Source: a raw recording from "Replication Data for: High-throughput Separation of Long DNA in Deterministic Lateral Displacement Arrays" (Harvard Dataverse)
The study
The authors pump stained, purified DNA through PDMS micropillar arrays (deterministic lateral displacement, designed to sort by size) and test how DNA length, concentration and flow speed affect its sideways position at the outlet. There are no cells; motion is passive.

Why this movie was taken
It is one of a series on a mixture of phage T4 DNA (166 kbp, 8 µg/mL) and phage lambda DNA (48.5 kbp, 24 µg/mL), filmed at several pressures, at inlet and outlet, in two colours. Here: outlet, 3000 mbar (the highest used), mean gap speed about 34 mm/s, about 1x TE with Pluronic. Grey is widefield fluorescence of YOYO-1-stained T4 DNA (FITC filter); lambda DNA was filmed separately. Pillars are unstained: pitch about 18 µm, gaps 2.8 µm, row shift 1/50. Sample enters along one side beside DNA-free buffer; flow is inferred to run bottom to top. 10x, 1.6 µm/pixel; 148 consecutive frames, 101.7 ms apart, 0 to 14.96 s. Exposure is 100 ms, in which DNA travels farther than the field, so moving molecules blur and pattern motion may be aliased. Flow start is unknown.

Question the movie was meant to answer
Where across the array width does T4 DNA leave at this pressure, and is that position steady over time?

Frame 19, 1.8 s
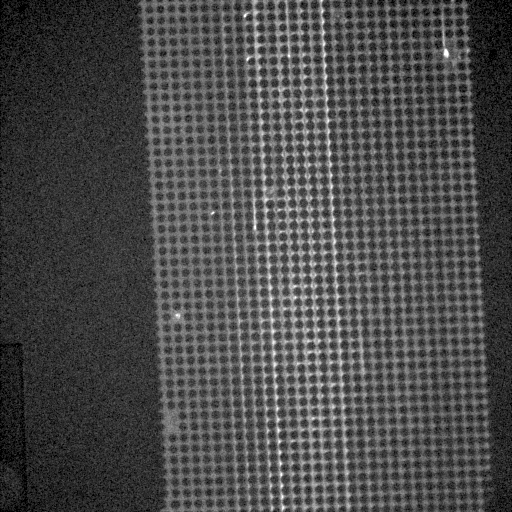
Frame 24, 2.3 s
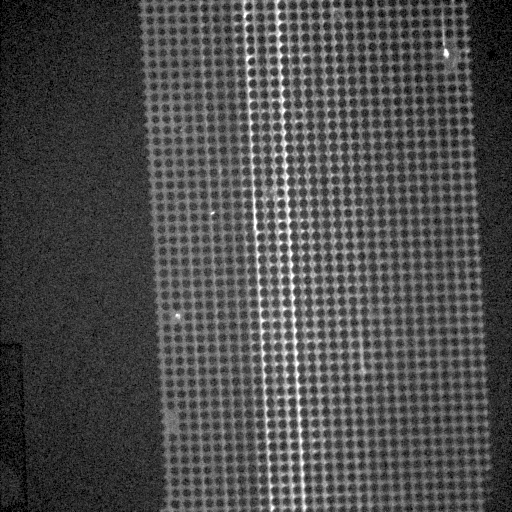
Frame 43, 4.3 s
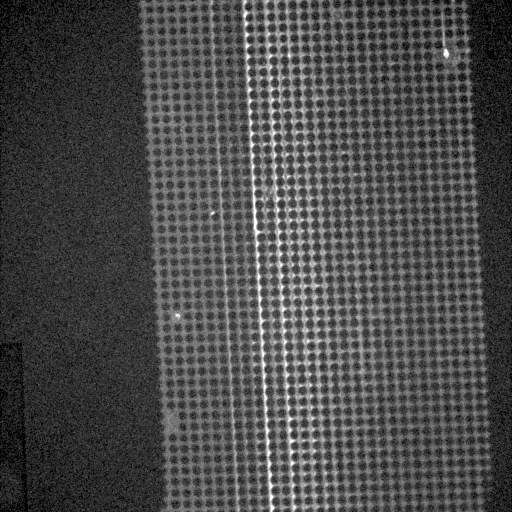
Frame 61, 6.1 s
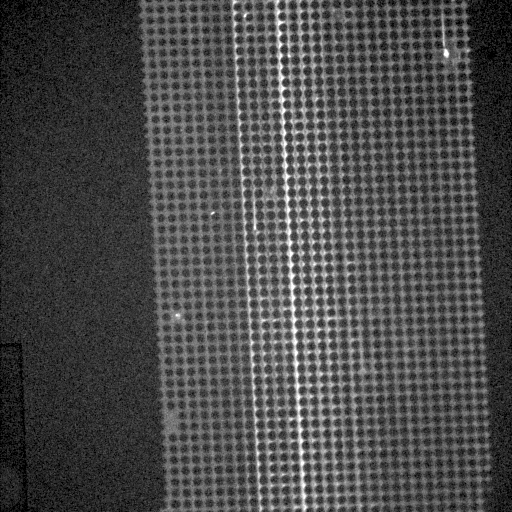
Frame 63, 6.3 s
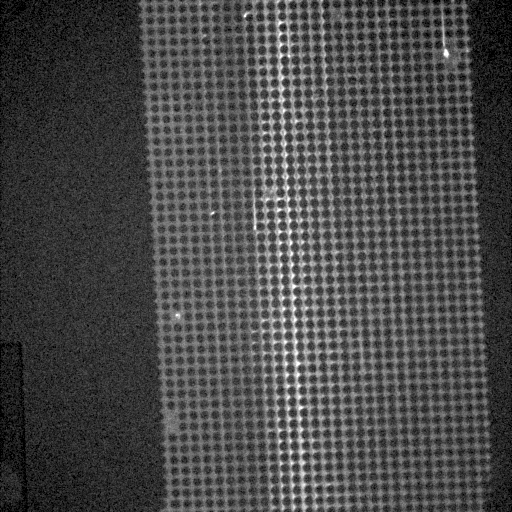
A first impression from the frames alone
T4 collects into lanes one gap wide, too dense and too brief to be counting noise. Seen: most of the excess brightness repeatedly fills one or two gaps along the whole view (1.2, 2.3, 3.4, 4.7, 6.1, 8.5, 12.6, 13.0 s), then leaves within one or two frames and reappears in another gap, often without filling the gaps between. Established inputs: 8 µg/mL of 166 kbp DNA is roughly 0.04-0.05 molecules per cubic µm. Inference: at 34 mm/s, a 2.8 µm gap passes about 400 T4 molecules per µm of channel depth in one exposure at feed concentration, and still tens per µm after tenfold dilution. Random counting should then vary by only a few to about 15 percent per µm of depth, and less in a deeper channel. Large changes in single gaps therefore imply collective arrival: patchy or entangled DNA in the feed, or streaks formed in the array. T4 at this concentration may be near coil overlap, so clustering is plausible well below the concentrations used in published DNA-wave work.

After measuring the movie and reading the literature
DNA leaves the pillars in one-gap-wide bursts
Long viral DNA pumped through a forest of tiny pillars leaves not as an even stream but in bursts, usually one gap wide; similar moving bursts are present at two much slower flows, so high speed is not needed to make them, though what makes them was not tested.

What was not tested comes first: no dilute DNA, bead or inlet recording was available, so the cause of the patches is inferred.

T4 DNA leaving this sorting array at 3000 mbar does not form a smooth band. Single gaps light up along the whole view: 76 events, 57 of them one frame long, 58 of them with both neighbours below half the peak. That isolation, 76%, is what independent columns give by chance (73±5%). Most edge gaps vary by 1-2 grey levels and the brightest gaps by 21-26, so lamp and camera do not explain it.

The first reader's arithmetic holds. The paper's 24 µL/h of sample at 8 µg/mL is about 30,000 T4 molecules per exposure, or 2,200-4,200 per bright gap if light share equals molecule share. Counting would give about 2% variation; 28-59% is seen, a variance 200-1,100 times too large. The DNA arrives collectively. Brightness reappearing in distant gaps is near the chance rate.

The slow movies suggest what the lanes are. In both T4 movies, at 100 and 200 mbar, streaks travel bottom to top within columns at about 0.6 and 1.1 mm/s. Isolated events are 3 of 3 and 13 of 17. Over the same 2 mm of passing fluid, contrast is 0.30 in both, within the fast movie's range for equally short records. With only 4 and 8 windows, a change of up to about 1.5-2-fold could be missed. Packet length is loose: 0.5-1.3 mm at 3000 mbar, about 1 mm for the coarse structure in slow movies, with finer 0.1-0.2 mm detail. At 100 mbar neighbouring columns vary together (ratio 2.05, p=0.03), which counts against strict single-gap independence. The 100 ms exposure itself draws packets into full-length lanes.

My preferred explanation (about 60%) is patchy DNA from the feed or inlet, stretched along the flow. Elastic instability, the paper's explanation, is less favoured as bursts do not need high speed, but the Deborah number is large even in slow runs. Snag shedding and stable aggregates remain.

The source paper already mentions instabilities in this sample stream. PMC10893274 attributes stripes at low speed to sample concentration fluctuations plus inlet focusing. What is left is gap-by-gap statistics and bursts at low pressure in one mixture: a quantified case of a known kind. Inlet recordings and a T4 dilution series would decide where the packets form.

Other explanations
1. Viscoelastic instability (the paper's explanation), about 20% as main cause. For: C/C* 0.53 plus lambda 0.62, De up to 5.0e4. Against: bursts also at 100 and 200 mbar; no detected swing or column-to-column wave in main (p=0.06). De is already about 950 at the slowest speed of the series, so it is not excluded.
2. Shedding from DNA snagged upstream in the same column, about 12%. For: snagged threads are visible, single-column confinement is natural. Against: 9 of 10 band columns had events. Not tested directly.
3. Stable aggregates or concatemers, about 8%. For: rare isolated lambda lanes (x=180 and 202, maximum about 50 on 14). Against: most T4 packets look graded and structured, an impression, not a count.
4. Locally slower DNA looking brighter: could raise contrast; does not by itself make moving packets; not measured.
5. Counting noise: rejected by about two to three orders of magnitude in variance.
6. Lamp, camera, focus or display artefact: rejected as the source of fluctuation. Exposure does shape it: the 100 ms projection turns moving packets into full-length lanes and sets their one-frame duration. Gamma was undone; the 15 s excerpt limits the slow movies.

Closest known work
Nearest: PMC9611613 (opened), the same data set: reports stream instabilities in this sample and postulates transient 'super-molecules'. Left as new: per-gap statistics, the counting-noise test, and similar bursts in two slow T4 movies.
PMC10893274 (opened, passages): pillar arrays at C/C* about 4; a caption says vertical stripes at lower velocity are 'most likely a combination of sample concentration fluctuations together with viscoelastic focusing occurring in the inlet channels', the closest match to the explanation here. Differs: lambda 400 µg/mL, regular and disordered arrays, stripes not quantified in the passages read.
PMC10603618 (opened, passages): waves with triangular pillars above overlap, with a De threshold; device-wide.
PMC5430809 (opened; keyword search found no passage, abstract only): elastic turbulence in entangled DNA in a rheometer.

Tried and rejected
Lane hopping or a swinging stream: not detected (sum-variance 0.83, p=0.06; jumps near chance).
Extra isolation of lanes: 76% against 73±5% expected from independent columns.
Device-wide pulsing: not in T4 at 3000 or 200 mbar (ratio 0.98), but shared variation is present in lambda at 3000 mbar (1.94, beyond all 5,000 shuffles) and in T4 at 100 mbar (2.05, p=0.03).
A fixed packet length across speeds: withdrawn as a firm claim; the fit gives 0.5-1.3 mm at 3000 mbar and slow traces have two scales.
Lag-1 matching: uninformative because of short records.

